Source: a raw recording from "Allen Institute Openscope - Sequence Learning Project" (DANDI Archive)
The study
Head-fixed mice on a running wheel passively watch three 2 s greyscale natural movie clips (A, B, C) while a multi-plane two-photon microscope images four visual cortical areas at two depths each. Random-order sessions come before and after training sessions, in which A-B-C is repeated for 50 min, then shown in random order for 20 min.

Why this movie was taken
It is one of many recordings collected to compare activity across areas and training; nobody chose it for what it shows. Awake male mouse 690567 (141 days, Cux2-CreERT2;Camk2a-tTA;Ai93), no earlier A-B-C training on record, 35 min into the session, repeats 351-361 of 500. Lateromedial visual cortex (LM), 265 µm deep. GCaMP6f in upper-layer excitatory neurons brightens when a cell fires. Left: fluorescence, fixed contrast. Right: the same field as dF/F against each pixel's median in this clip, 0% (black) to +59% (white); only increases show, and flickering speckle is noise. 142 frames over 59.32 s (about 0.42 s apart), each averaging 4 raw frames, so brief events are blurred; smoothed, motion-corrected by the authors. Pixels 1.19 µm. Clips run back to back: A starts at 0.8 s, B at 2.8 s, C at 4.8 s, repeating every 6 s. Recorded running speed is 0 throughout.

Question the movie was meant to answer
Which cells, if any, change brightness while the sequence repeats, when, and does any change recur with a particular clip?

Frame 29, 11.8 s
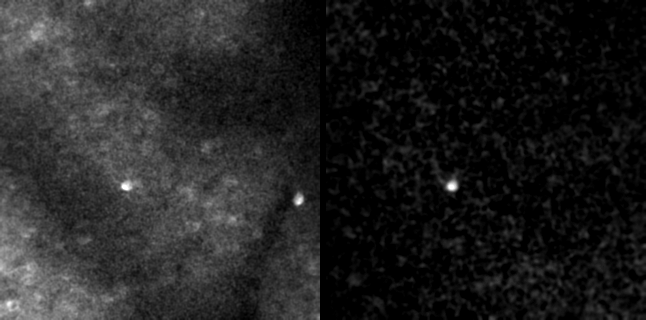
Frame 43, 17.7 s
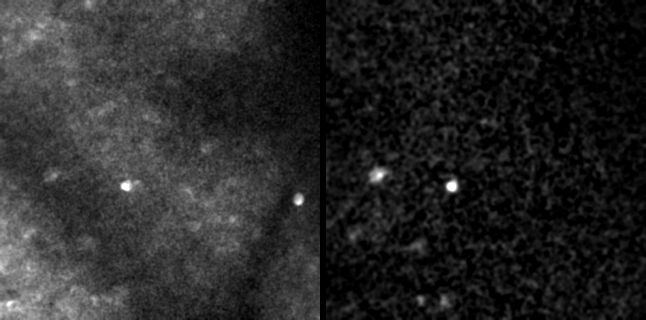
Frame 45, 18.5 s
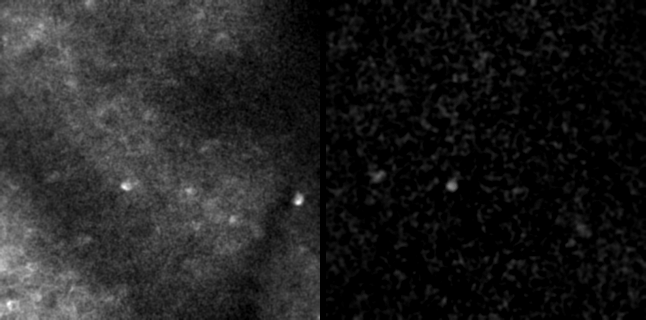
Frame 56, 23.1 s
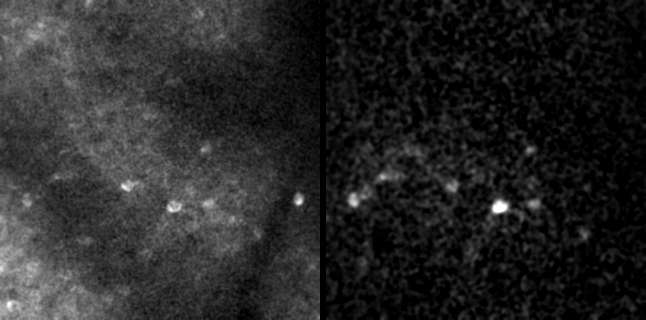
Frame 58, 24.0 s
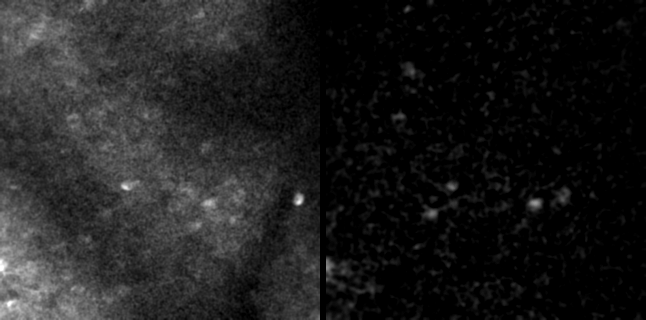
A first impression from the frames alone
Two separate LM neurons fire at a steady phase of clip B, with gain from absent to saturated. Seen: the margin neuron fires in eight of ten B clips and the dominant neuron clearly in seven, both usually starting about 0.7-1.4 s in. They fail partly independently: both miss the sixth B, and only the dominant one misses the seventh. The earlier summary reports that this alignment exceeded within-cycle reshuffling. Inference: a mid-B feature or sequence position sets the timing, while excitability or input gain sets the size. Fixed order cannot separate B content from 'after A' or from a fixed delay.

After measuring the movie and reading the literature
Two neurons fire mid-clip B, with variable strength
In one mouse watching three film clips in a fixed loop, two separate brain cells lit up at nearly the same moment of the second clip on seven or eight of ten repeats but with very different strength, and three days later only one of the two was still reliably timed to that moment.

First, what is missing. Whether these cells follow the content of clip B or its place after A is untested: in the one random-order minute only 8 of 95 cells are clip-selective at p<.05, about 5 being expected, and both cells are almost silent. There is no pupil record, so the cause of the variable size is untested too.

What is seen: two well-separated LM neurons brighten part way through clip B. The margin cell responds in 8 of 10 B clips, the dominant cell clearly in 7 and weakly in one. Half-rise comes at 0.68 and 0.66 s. Both miss the sixth B; only the dominant one misses the seventh. Each is locked to the loop at p=5e-5 and stays so when any cycle is dropped. At seven false loop lengths 1-4 of 79 cells pass p<.05, against 27 at the true one.

Could processing have made this? Averaging four raw frames (0.42 s) blurs onset, so the two latencies cannot be ranked, and fixed contrast clips the dominant soma, so its largest sizes are lower bounds. Neither creates locking. The excerpt is 10 of 500 repeats, so reliability may differ elsewhere. Median-based dF/F was not used for the traces. Field brightness does peak at the same phase, but varies only 0.96-1.05, and changing the neuropil weight has no effect.

Three days later, in the same field (r 0.86), the margin cell again locks mid-B (p=5e-5). Yet its largest transient in that movie, 0.49 at 37.4 s, falls in clip A. The dominant cell fires strongly in only two B clips and does not pass (p=0.087; 0.39 in the worst leave-one-out). Of 27 cells locked in the main movie, 15 lock again but only 5 at the same phase, no more than chance phase agreement would give. The margin cell is therefore one case, not a rule.

Against a common gain: the two cells' sizes correlate in the main movie (rho 0.62, p=0.054) but not later (0.07), and population activity runs opposite to both. Running was zero here. In its later movie the margin cell, but not the dominant, tends to weaken with running.

About a third of cells lock to the loop here and in another mouse's V1. PMC8397750 describes the same behaviour in V1: movie-locked episodes, stochastic trials, unstable gain. What remains new is area and setting, in 2 cells. All 500 repeats, with random-order B clips sorted by the preceding clip and pupil size, would decide the rest.

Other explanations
(1) Response to sequence position or 'B after A', not B content: about 10-15%, not excluded. For: near-silence in the random block, where the margin cell's one small event (0.11-0.12 at 41.7 s) falls in a B after A. Against: 1 of 3 A-to-B transitions; of 22 main cells with a peak above 0.4, 12 are also below 0.15 in that block (5 of 11 locked, 7 of 11 unlocked), so silence is common and not specific to B cells; local image match there is only 0.74 for the dominant cell (0.93 margin), so plane offset is a further explanation for the dominant. (2) Shared arousal or gaze as part of the gain: about 30-40%. For: gains of the two cells correlate in main (rho 0.62, p=0.054, n=10); margin gain falls with running in the later movie (rho -0.62, p=0.055). Against: gain correlation 0.07 in the later movie; dominant versus running 0.02; running 0 throughout main; population activity does not drop at B6 and anticorrelates with both gains (rho -0.65, -0.71). (3) Chance locking: under 1% for both in main; not excluded for the dominant cell in the later movie. (4) Neuropil or field-wide brightening: under 3% for the cells, although the field median itself locks to the loop and peaks 1.0 s into B, the same phase (p=0.0006 main, 5e-5 later; range only 0.96-1.05). Its correlation with the cells is 0.29 and 0.20, against cell transients of 0.3-0.8. The neighbour 11 px from the dominant cell shows no B excess (p=0.81) but does lock weakly (p=0.013, all values below 0.1). (5) Axial motion: under 3%; field similarity to its median is 0.82-0.85 in every B and highest at the missed B6.

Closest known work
Nearest: PMC8397750 (opened): mouse V1 L2/3 excitatory cells answer repeated natural movies in brief 'spiking episodes' precise in time, stochastic from trial to trial, with gain that changes across weeks. Same: fixed timing, variable size. Differs: V1 not LM, one 30 s movie not a 2 s A-B-C loop, GCaMP6s, weekly sessions. PMC8397766 (passages opened): movie responses in V1 drift across sessions; states that higher visual areas remain to be tested. PMC9731438 (passages opened): Allen natural-movie drift, V1, three sessions. PMC10849505 (passages opened): trained ABCD sequences in V1 L2/3; decorrelated, more stimulus-locked responses after training; a held-element omission test, which this movie lacks. PMC10619982 (not opened, abstract only): movie-fields in visual and hippocampal areas. Left as new: only the area (LM) and the looped-clip setting, in 2 cells.

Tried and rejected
Rejected: chance locking in main (permutation, leave-one-out, seven false periods); neuropil weight; lateral motion; focus change at B6; a field-wide lapse at B6; running as a common gain factor. Withdrawn from my first draft: that the dominant cell's second, early-C transient varies independently of the first. Levels in the two windows correlate (rho 0.78, p=0.013, n=9, partly carry-over of slow decay); late rises do not (rho -0.23, p=0.55), so independence is undecided. Also withdrawn: any general statement that phase outlasts gain. Uninformative: B versus order in the random block.

